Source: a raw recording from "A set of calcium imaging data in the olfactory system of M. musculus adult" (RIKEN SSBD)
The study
In vivo two-photon GCaMP imaging of the adult mouse olfactory system, from sensory neurons to mitral/tufted (M/T) cells. The collection compares activity during nasal airflow (natural breathing, artificial sniffing or continuous flow) and during odors at several dilutions.

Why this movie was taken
It is one trial of an odor series, nonanone at 1:100 (dilution inferred from the file name), in a living tracheotomized mouse. GCaMP3 reports calcium, inferred to be in M/T dendrites in glomeruli. Artificial sniffing is inferred at one cycle per 0.6 s. Both panels show the same 509 x 509 µm field. Left: fluorescence in gray, lightly smoothed. Right: dF/F against the mean of 48-53 s (4 µm blur, detector offset not subtracted): black no change, red +30%, yellow +80%, white +150% or more, blue -25%, cyan -50%. The 88 frames are 0.429 s apart (3-frame running mean), covering 39.9-77.3 s of an 81 s recording. Stimulus times are not recorded; onset at about 55 s is inferred from signal timing in sampled trials of the series, and the offset is unknown. There is no motion or bleaching correction. Single sniffs cannot be resolved; fast flicker or banding may be aliasing.

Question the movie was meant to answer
Does calcium signal in this field change around the inferred odor time, and if so where, in which direction and for how long?

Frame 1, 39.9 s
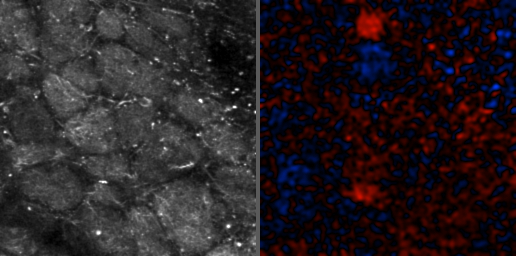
This is the glomerular layer of a living mouse's olfactory bulb. The rounded territories separated by darker borders are glomeruli, where axons of sensory neurons expressing the same odorant receptor excite the apical dendritic tufts of mitral and tufted cells. GCaMP3, probably in those tufts, gives the diffuse glow of each glomerulus, and the brighter threads between and across them are probably dendrites. Periglomerular and short-axon cells, not identifiable here, are known to add inhibition within and between glomeruli. Because the mouse breathes through a tracheotomy, artificial sniffs drive its nasal airflow; in other work, airflow alone activates many sensory neurons mechanically. The trial asks which glomeruli nonanone, a ketone, excites or suppresses on top of that rhythm.

About 15 s before the inferred odor onset, the network is already active but not uniformly so. One small glomerulus sits roughly 20% above its own 48-53 s level, while the larger one beside it sits about 10% below; another small glomerulus farther away is raised by about 15%. Because these differences fill whole glomeruli, they probably reflect local changes in tuft calcium, either spontaneous or a slowly sampled sniff cycle. A single frame cannot show whether the opposed neighbours reflect lateral inhibition or different sniff phases. Most other glomeruli stay near baseline, within speckled noise.

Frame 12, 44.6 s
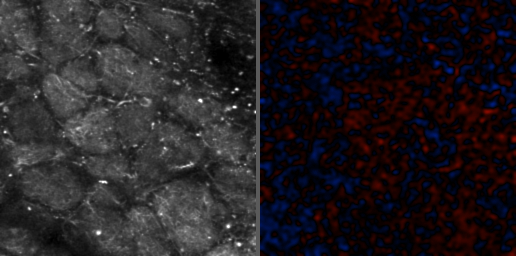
The glomeruli are still fluctuating one by one before the odor, and no lasting response has built up. The opposed neighbours lose their difference together: the small glomerulus's rise and the larger one's dip fade within about 2 s, so neither was a sustained state. The other small glomerulus is still raised at 40.8 s along with the territory beside it, weakens, rises alone at 42.5-42.9 s, and is back near baseline by 43.8 s. Since the first small glomerulus does not rise with it, a shared brain movement or a uniform change in drive is an unlikely cause.

Probably each glomerulus's tufts receive brief bursts of input, from airflow-activated sensory neurons or local circuit activity, and calcium then clears. A slowly sampled sniff rhythm could also produce such comings and goings. By 44.6 s only weak, patchy deviations remain, so an odor response must be larger or longer than these transients to stand out.

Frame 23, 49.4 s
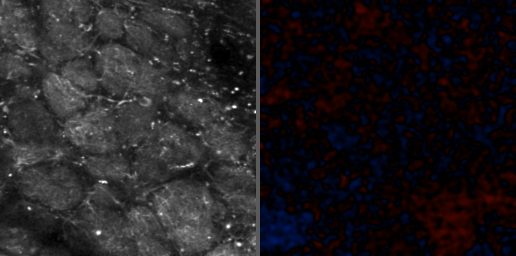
Individual glomeruli keep taking turns being active, still several seconds before the inferred odor onset. The clearest event is in a small glomerulus wedged among larger ones. Its GCaMP3 signal is weakly raised at 46.3-46.8 s, peaks at roughly 15% at 47.6 s, fades by 48.5 s and is essentially gone at 49.4 s. Probably its tufts received a brief burst of excitation and then cleared the calcium.

A nearby narrow glomerulus dips by about 6% at 46.3-46.8 s, then rises as much at 48.5 s while the small one is declining and the large oval one on its other side dips by about 3%. These shifting pairings argue against fixed antagonism between neighbours, though transient lateral inhibition or slowly sampled sniff phases could contribute. By 49.4 s both have settled, and a large glomerulus is mildly raised while a distant one is lowered, each by about 5%. Since frames from 48 s belong to the reference period, this fluctuation is built into the baseline and sets the size a nonanone response must exceed.

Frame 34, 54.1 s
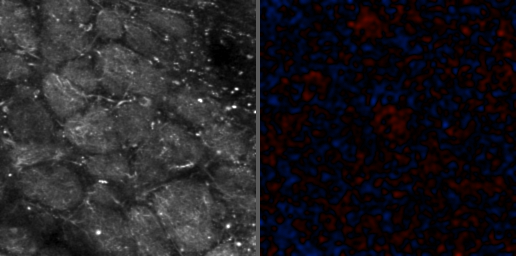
The glomeruli stay in their pre-odor pattern, with brief, unsynchronized swings and no lasting response. The large glomerulus raised at 49.4 s falls slightly below its mean by 51.1-51.5 s. At 50.2 s another small glomerulus, next to the bright thread-filled one, rises by about 5% while the one beneath it, which peaked at 47.6 s, dips. The riser is back at baseline by 51.1 s while the other remains about 5% low, so their opposition is again short-lived. Weak inhibition between neighbours could contribute, but so could separate bursts of input or slowly sampled sniffs.

A faint, widespread lowering of about 1% at 51.5-51.9 s gives way to a near-flat field at 52.4-53.2 s, perhaps a brief lull in shared airflow drive, though it is close to the noise.

At 54.1 s calcium is mildly raised in a round central glomerulus, in a small one far from it, and at one end of an elongated one. These rises are only about 5%, well within the earlier spontaneous range. They could be the first tufts recruited by nonanone, but only persistence or growth would separate that from ongoing activity.

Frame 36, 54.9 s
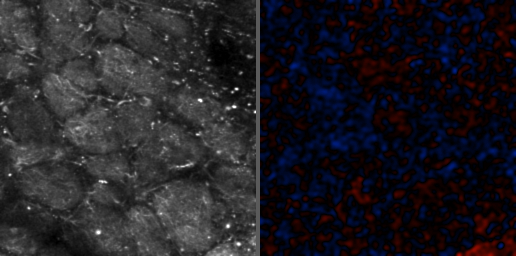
The glomeruli are starting to diverge as the inferred odor onset arrives, with some tufts gaining calcium while a group of neighbours loses it. The clearest gain is in a glomerulus cut off by the field's edge at one corner: at baseline at 54.5 s, it is raised by about 10% at 54.9 s, more than its own earlier fluctuations. This could be the first nonanone-driven input, although the running average could make it appear up to one frame early, and other glomeruli have swung further spontaneously. A small glomerulus beside the large oval one and a large upper glomerulus rise by only about 3%, which is within noise.

The rises at 54.1 s look less like early recruitment. The elongated glomerulus's raised end fades within 0.4 s, the small distant glomerulus fades by 54.9 s, and the central one weakens.

Meanwhile the elongated glomerulus and the adjoining bright one dip together, by about 3-5%. Lateral inhibition through periglomerular or short-axon cells is possible, as is a shared drop in airflow drive.

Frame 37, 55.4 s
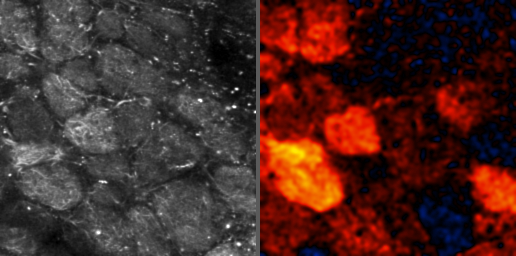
A selected set of glomeruli has now switched on together, the first change clearly beyond the spontaneous swings and probably the nonanone response. Within one 0.43 s step, the large oval glomerulus and the narrow one capping it go from near baseline to roughly 50-65% above it. The bright, thread-filled glomerulus beside them and one at the opposite edge rise about 35%, and a pair at the upper corner and another across the field about 20%. The running average probably understates this fast rise.

The sharp borders fit receptor-specific input: sensory neurons sensitive to this ketone probably release glutamate onto their own glomeruli, and calcium enters the mitral/tufted tufts there. The weak glow between them could be nearby dendrites or out-of-focus signal.

Part of a large lower glomerulus dips by about 3%, perhaps through lateral inhibition, but within the earlier range. Of the gains at 54.9 s, the one in the corner glomerulus persists and roughly doubles, so it was probably an early sign of this response. The two weaker gains do not grow, and the bright glomerulus, lowered then, is now a strong responder.

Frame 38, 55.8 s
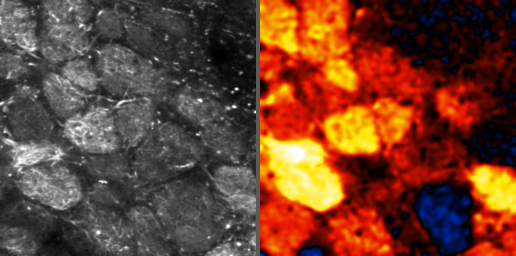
The nonanone response is growing and recruiting a second set of glomeruli. Calcium in the first responders keeps climbing: the large oval glomerulus and its narrow cap reach about 110-130% above baseline, and the bright thread-filled one and the edge one about 75-85%. Two glomeruli that were near baseline at 55.4 s, a small one below the upper pair and the one adjoining the bright one, jump to roughly 70% and 55% in a single step. Their sensory neurons probably cross threshold later, perhaps because their receptors bind this ketone less well, or perhaps on the next sniff.

The lower glomerulus's dip now fills its whole sharply bounded territory, averaging about -8%. That is a small change, but larger than this glomerulus's own earlier swings and confined to its outline, so it looks like part of the response rather than ongoing fluctuation. Lateral inhibition from the active glomeruli could cause it, as could odor suppression of its airflow-driven input. Weaker rises elsewhere may be mild activation or out-of-focus signal, but the field's sparse corner stays nearly flat, arguing against uniform brightening.

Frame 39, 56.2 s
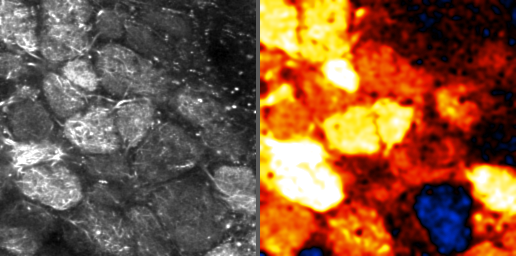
The nonanone response is still building, and the later-recruited glomeruli are now catching up with or overtaking early ones. The small glomerulus below the upper pair doubles in one step, from about 70% to 150% or more. The one adjoining the bright thread-filled glomerulus climbs from about 55% to 110%, slightly above that neighbour. Late onset therefore does not mean weak drive, which weakens my suggestion of poorer receptor binding; slower odor delivery to those sensory neurons or a different sniff phase could also delay them.

Most of the large oval glomerulus and its cap now reaches the 150% display limit, so further growth there is hidden. Calcium probably accumulates because continuing input outpaces clearance, with slow GCaMP3 kinetics adding to the climb. The adjoining glomerulus's short tapering stalk brightens with it, perhaps a dendrite entering the tuft.

The lower glomerulus sinks slightly further, from about -8% to -11%, as its neighbours rise, so its suppression is sustained but grows far less than the excitation does. The narrow glomerulus beside it is not suppressed yet.

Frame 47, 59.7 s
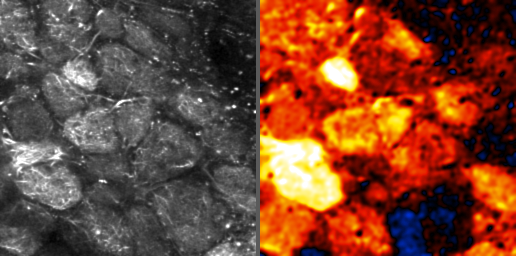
The nonanone response has peaked, at about 57 s in the strongest glomeruli, and is splitting into glomerulus-specific time courses. The glomerulus adjoining the bright thread-filled one holds near 140% at 56.7-57.5 s, then falls to about 80% by 59.2 s; the upper pair drops from 100-125% to 45%, while the large oval glomerulus and its cap have only begun to dim by 59.7 s. Sensory adaptation or presynaptic inhibition could differ between inputs, although display saturation hides the strongest peaks. An elongated upper territory instead climbs slowly from about 56.2 s, reaching 60% by 59.7 s, perhaps through delayed input or release from inhibition.

A process and a rounded end above the small strong responder brighten with it and reach about 100% by 57.1 s. They could be a tufted-cell dendrite and soma excited through that tuft, but the process then dims while the rounded end stays above 90%, so they may not be one cell.

Suppression shifts too: the lower glomerulus largely recovers from 58 s, while its narrow neighbour sinks gradually from 56.7 s to about -10% by 58.4 s and stays there. The lower one's early dip was therefore transient, and its recovery while the oval glomerulus stays active argues against inhibition simply tracking that neighbour's activity.

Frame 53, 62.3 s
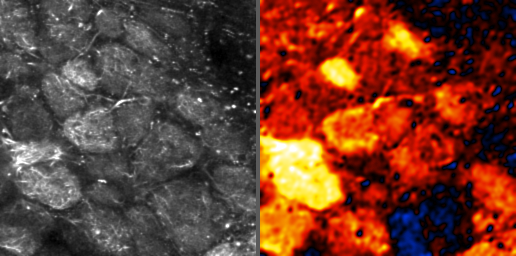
Most responding glomeruli are now losing calcium at their own rates while one late responder still gains, so the nonanone response is being redistributed rather than simply switching off. The small strong responder falls from about 145% to 100%, and the large oval glomerulus and its cap from about 120% and 140% to 105% and 130%. Their gradual decline fits weakening but continuing input, probably from sensory adaptation or presynaptic inhibition. Fading odor is possible, since the offset is unknown.

The glomerulus adjoining the bright thread-filled one halves, from about 70% to 35%, while that neighbour eases only from 55% to 45%, with a slightly stronger rim than core. Dendritic branches within one glomerulus may therefore carry unequal calcium. A bright thread along their shared upper border stays near 80-85%, so it probably does not simply follow the fading tuft.

The elongated upper territory climbs further, to roughly 75%. The narrow suppressed glomerulus stays near -10% as its excited neighbours weaken, so its inhibition, or its loss of airflow-driven input, outlasts their peak.

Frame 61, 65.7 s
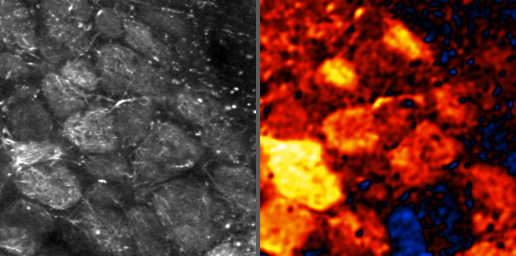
The nonanone response is now in slow, uneven decline, with no abrupt drop that would mark odor offset. The glomerulus adjoining the bright thread-filled one falls from about 35% to 20%, and the small strong responder from about 100% to 75%. The large oval glomerulus and its cap remain near 85% and 110%, and a large glomerulus below the fading one holds at about 25%. Such persistence, 10 s after onset, probably needs continued input, because GCaMP3 normally decays within about a second. The late upper territory peaks near 87% at 63.1-63.6 s, then drops to about 60% by 65.7 s, so it too now weakens.

The thread above the fading tuft stays near 75%, strengthening the case that it belongs to a cell driven elsewhere. The process and rounded end above the small responder dim roughly in proportion to that tuft, which is compatible with a link but does not show one, since most responders fade together.

The narrow suppressed glomerulus stays near -10% as excitation wanes, so inhibition scaled to its immediate neighbours' activity looks less likely than sustained loss of its own drive or inhibition from farther away. The lower glomerulus beside it remains within a few percent of baseline.

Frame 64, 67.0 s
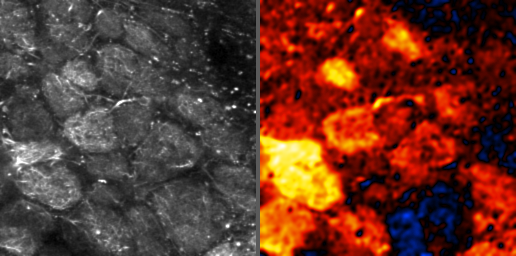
The nonanone response persists about 12 s after onset, now as a slow decline in some glomeruli and a near-plateau in others. The large oval glomerulus and its cap are still near 80% and 110%, and the small strong responder near 75%, so their tufts are probably still receiving input. The late upper territory weakens slightly, to just under 60%, and the glomerulus adjoining the bright thread-filled one has levelled off near 20% while the thread above it stays near 75%.

The lower glomerulus sinks a little, to about -5% at 66.6 s, and is back near -3% at 67.0 s. This is within the size of its pre-odor swings, so it is weak evidence for renewed suppression; a slowly sampled sniff phase could explain it. Its narrow neighbour remains near -8 to -9%, steadier and more lasting. The large responder above it strengthens slightly at 66.1-66.6 s, then drops back to about 20% by 67.0 s, a swing no larger than the earlier spontaneous ones.

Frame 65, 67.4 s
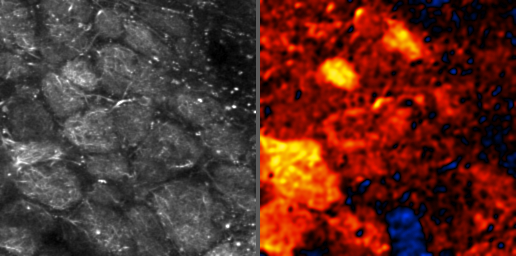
Several glomeruli lose calcium together in one step, a sharper drop than the slow decline so far. The bright thread-filled glomerulus falls from about 40% to 20%, the large responder below its neighbour from about 20% to 10%, the large oval glomerulus from about 80% to 50% and its cap from about 110% to 75%. Because the running average softens fast changes, the underlying fall may be steeper. Odor offset could be starting, but a shared dip in airflow drive or a slowly sampled sniff phase is also possible.

The drop is not universal: the small strong responder and late upper territory hold, and the glomerulus adjoining the bright one rises slightly, to about 25%. The small glomerulus below the bright one nearly doubles, from 12% to 23%. A uniform loss of signal is therefore unlikely, and so is a simple simultaneous shutdown of all inputs.

The lower glomerulus, slightly low until now, crosses above baseline, to about +5%, in the same step, which could be release from inhibition as its neighbours lose drive. Its narrow neighbour stays near -9%, showing that its sustained suppression is separate.

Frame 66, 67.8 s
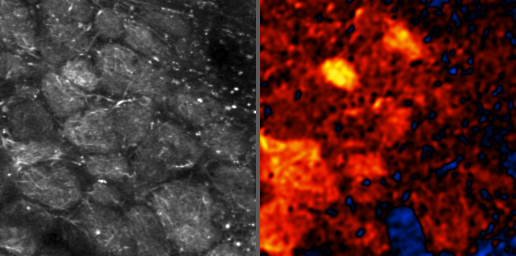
Many nonanone-driven glomeruli lose calcium for a second step, so the drop at 67.4 s now looks less like a brief swing and more like a real withdrawal of input. The large oval glomerulus falls to roughly 30% and its cap to 45%, more than halving within about 0.9 s. That speed is close to GCaMP3's own decay, as expected if sensory drive largely stops. The bright thread-filled glomerulus nears baseline, as does one beneath the oval; the late upper territory also weakens slightly. Odor offset is the simplest reading, though a shared airflow dip remains possible.

The small strong responder stays near 80%, so its input has not ended; perhaps its neurons are more sensitive and follow lingering odor longer. The adjoining glomerulus holds near 25%.

Two glomeruli gain as the others fall. A small one below the bright one rises to about 35%, well above any of its pre-odor swings, and the lower glomerulus, suppressed early in the response, climbs to about 13% above baseline. Both could be released from inhibition when the odor-driven input stops. The narrow suppressed glomerulus stays near -8% as its neighbours fade, so its suppression does not follow their excitation.

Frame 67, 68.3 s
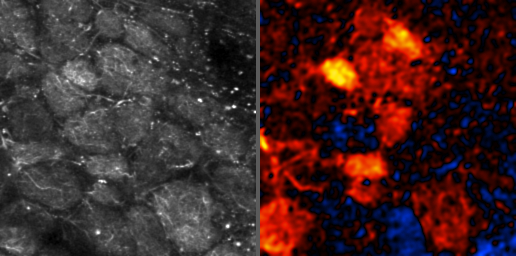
Nonanone-driven input has probably stopped for many of these glomeruli, because the large oval glomerulus completes its collapse, from roughly 30% to near baseline in one 0.43 s step, and its cap falls to about 15%. This third successive drop makes a brief airflow dip less likely. A few thin dendrites in the oval tuft stay near 25-30% after the diffuse tuft signal has gone. Thick dendrites may clear calcium more slowly than fine branches, or these may belong to cells still driven elsewhere.

The bright thread-filled glomerulus slips slightly below baseline and the corner glomerulus falls to about -15%. Lingering inhibition, or sensory neurons firing below their airflow-driven rate after adaptation, could cause this.

Two glomeruli instead show an off-response. The small one below the bright one climbs to about 45%, and the lower glomerulus, inhibited at odor onset, fills with a rise of about 15%. Both recur at this moment in two other nonanone trials of the same field, so they are probably rebound or release from inhibition; off-responses are also known in juxtaglomerular interneurons [PMC3578271]. A weaker rise beneath the small one did not recur and may be spontaneous.

The small strong responder and late upper territory hold, while the narrow glomerulus stays suppressed, so recovery is still glomerulus-specific.

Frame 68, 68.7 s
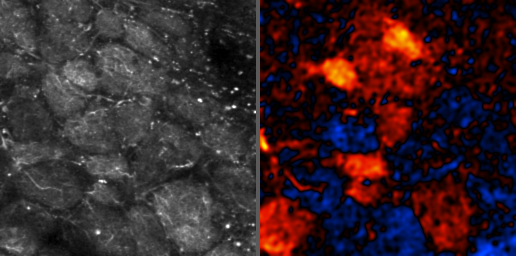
Glomeruli that lost nonanone drive are now slipping below their pre-odor level. The large oval glomerulus goes from near baseline to a few patches slightly below it, the dip in the bright thread-filled one spreads across most of its territory at about -7%, and the edge glomerulus and another responder across the field reach about -5%; the corner glomerulus is lowest, near -20%. All of these responded to the odor, while the field's sparse, weakly responding side stays at baseline. That pattern favours adapted sensory neurons firing below their airflow-driven rate, or lingering inhibition, over a shared lull in airflow.

Within the oval tuft, one bent dendrite fades to about 20% while its surroundings go negative. Its steady fall fits slow clearance from a thicker branch, though a cell driven elsewhere is not excluded.

The small strong responder weakens from about 75% to 55%, perhaps beginning its own delayed decline, while the late upper territory holds. The small off-responding glomerulus eases but stays near 35-40%, so its rise has probably peaked, and the lower glomerulus's rebound holds near 14%.

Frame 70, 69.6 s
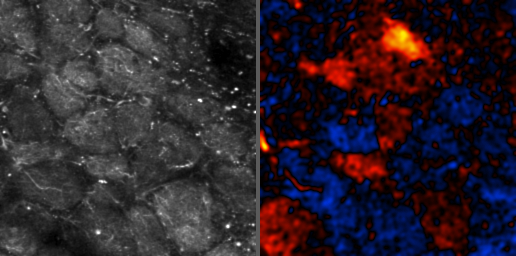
The small strong responder is now losing its nonanone drive, about a second after the large oval glomerulus collapsed. Its tuft falls from about 55% to 25% over 0.9 s, so the weakening at 68.7 s was indeed the start of its own decline. Lingering odor acting on more sensitive sensory neurons could explain the delay. The late upper territory still holds at its earlier level, so shutdown remains glomerulus-specific. A short process at the small responder's side keeps about 30% as the tuft fades, perhaps because a thicker dendrite clears calcium more slowly. The rounded end above it is already back at baseline, having dropped before the tuft did, so it was probably not driven through this glomerulus.

The small off-responding glomerulus eases to about 20% and the lower glomerulus to about 7%, so their rises were brief rebounds or releases from inhibition.

Mild dips of 5-8% now cover more of the oval, the edge glomerulus and the responder across the field, while territory that barely responded stays near baseline, so post-odor undershoot explains them better than a shared drop in airflow drive. Undershoot does not simply scale with excitation, because the strongly driven upper pair only returns to baseline. The narrow suppressed glomerulus remains near -7%.

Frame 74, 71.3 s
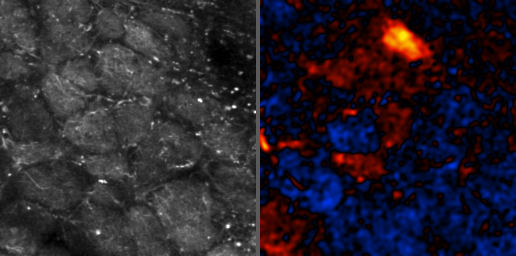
The remaining nonanone responses are tapering off, except in the late upper territory, which holds near 60-70% about 3 s after the large oval glomerulus collapsed. This is too long for GCaMP3 decay alone, so its tufts probably still receive input. Slow odor delivery to, and clearance from, its sensory neurons could explain both its late rise and its persistence, although slow focus drift is not excluded.

The small strong responder falls to about 13% by 70.4 s and then levels off. The off-responding glomerulus also weakens, to about 10% by 70.4 s, keeping one stronger end. The bent dendrite in the oval tuft outlasts the tuft by over 2 s but fades steadily and fragments by 71.3 s, as expected if it simply clears calcium slowly.

The bright thread-filled glomerulus and the oval stay near -8%, while the glomerulus adjoining the bright one remains slightly raised. The lower glomerulus loses the rest of its rebound and sinks to about -5%, joining a broad, mild dip with the narrow suppressed one, which has not recovered. Reduced airflow drive or lingering inhibition could contribute.

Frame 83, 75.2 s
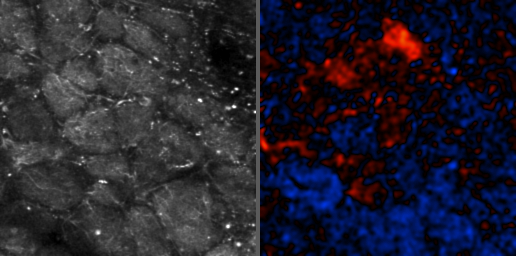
The last sustained nonanone response is now fading, about 5 s behind the shutdown of the large oval glomerulus. The late upper territory falls steadily from about 60% to 30%. This decline is far slower than GCaMP3's own decay, which fits input that weakens gradually, perhaps as odor clears from its sensory neurons.

The oval glomerulus instead sinks slightly further. Its dip, patchy at 71.3 s, fills most of the tuft by 72.6 s and stays near -10%, while the bent dendrite remains only as a line near baseline. Since it follows the glomerular outline and lasts seconds, adaptation or lingering inhibition is likelier than a brief airflow lull. Territory that barely responded also slides to about -3%, so bleaching or slow drift may deepen every late dip a little. The bright thread-filled glomerulus starts to recover by 75.2 s.

As the off-responding glomerulus fades, the small one beneath it rises from about 73.4 s to roughly 10-15% at 74.3 s, then eases. That matches its pre-odor transients, so ongoing local activity is probably re-emerging.

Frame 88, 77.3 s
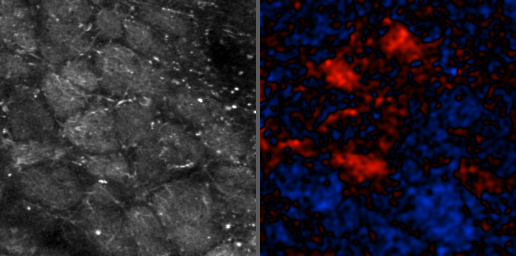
The field is returning to locally varying activity as the aftermath of the nonanone response resolves, though not yet fully. The small off-responding glomerulus rises again, from patchy at 76.0 s to roughly 20% across its whole territory at 77.3 s, while the one beneath fades to near baseline. This second rise, 9 s after the first, shows that the glomerulus can also burst without an odor offset, as glomeruli did before the odor; it is under half the size of the first, which coincided with the collapse of the oval. The small strong responder also picks up again to about 20% after a lull near 76.4 s.

Meanwhile the large oval glomerulus's dip holds near -10% until 76.4 s, then thins and breaks up, and the bright thread-filled one returns near baseline. Adaptation or inhibition is probably wearing off, arguing against bleaching as the main cause of their dips.

The late upper territory eases to about 20-25%, still the slowest decline. The broad lowering shrinks mainly onto the lower glomerulus, which averages about -10%, so some local suppression persists as the movie ends.

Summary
In the olfactory bulb, sensory neurons sharing a receptor excite mitral/tufted dendrites within their own glomerulus, and local interneurons can inhibit them. Before the odor (39.9-54.5 s), individual glomeruli rose by up to about 20% or dipped by up to about 10%, probably from airflow-driven or local input. At 55.4 s a selected set switched on together, led by the large oval glomerulus and its cap, with a corner glomerulus already rising at 54.9 s. Others joined at 55.8 s, and the strongest exceeded 150% by 56.2-57.5 s. A late upper territory climbed slowly from about 56 s to a peak near 63 s. One lower glomerulus dipped to about -11% at onset and recovered, while its narrow neighbour sank from 56.7 s to a lasting -10%. Excitation declined unevenly, probably through adaptation or presynaptic inhibition with input continuing. Between 67.4 and 68.3 s the oval glomerulus collapsed to baseline, suggesting odor withdrawal, while a small glomerulus (about 45%) and the lower one (about 15%) rose. The small strong responder followed by 69.6 s, and the late territory faded to about 20-25% by 77.3 s. Meanwhile, the oval and bright thread-filled glomeruli dipped by about 10% and partly recovered, and local fluctuations re-emerged.

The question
Yes, calcium changes around the inferred odor time, in both directions. The response stands out from 55.4 s, against the weak, unsynchronized swings before it. Increases fill selected glomeruli and some dendrites (55.4, 56.2, 65.7 s). Decreases are fewer and about ten times smaller: the lower glomerulus dips early, and its narrow neighbour stays near -10% for over 10 s (65.7, 68.3 s). Many increases last about 12-13 s, but some fade sooner and the late territory remains raised at 77.3 s. A third kind of change comes at the end, when two glomeruli rise as the others fall (67.8, 68.3 s).

Two other nonanone trials of the same field repeat the onset, the collapse from 67.4 s, the late territory, both decreases and both end rises, which ties them to the stimulus rather than to chance. Stimulus times are still inferred and no odor-free trial was seen, so attribution to nonanone itself rather than to a change in airflow is incomplete, and changes of a few percent overlap ongoing activity.

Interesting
1. *Onset and offset differ between glomeruli.* The small strong responder starts one frame late and outlasts the oval; the upper territory lags by seconds at both ends, in all three trials. This could reflect receptor sensitivity, odor delivery or circuit dynamics. I am confident of the timing differences, not their cause. Repeated dilutions with recorded valve times, plus imaging of sensory axons, would help.

2. *Two kinds of suppression.* The lower glomerulus dips at onset and rebounds above baseline at offset, as expected if odor-driven inhibition is released. The narrow one stays low while the oval peaks and collapses, and does not rebound, which suggests loss of its own airflow-driven drive. Independence from neighbours does not exclude lateral inhibition, because strong lateral inhibition of mitral/tufted cells comes from a few unorganized surrounding glomeruli [PMC6367436]. Confidence in the time courses is good, in the mechanisms moderate. Compare odor with and without nasal airflow, and block GABA receptors locally.

3. *Dendrites depart from their tuft.* At 68.3 s thin processes outlast the oval's diffuse signal, and a thread stays high above a fading tuft at 65.7 s. The oval's bent dendrite fades smoothly over about 3 s, which fits slow clearance; the thread collapses with the odor, so it is probably driven by another responding glomerulus. The difference is clear, its cause uncertain. Sparse labelling with fast volumetric imaging could trace each process to its soma.

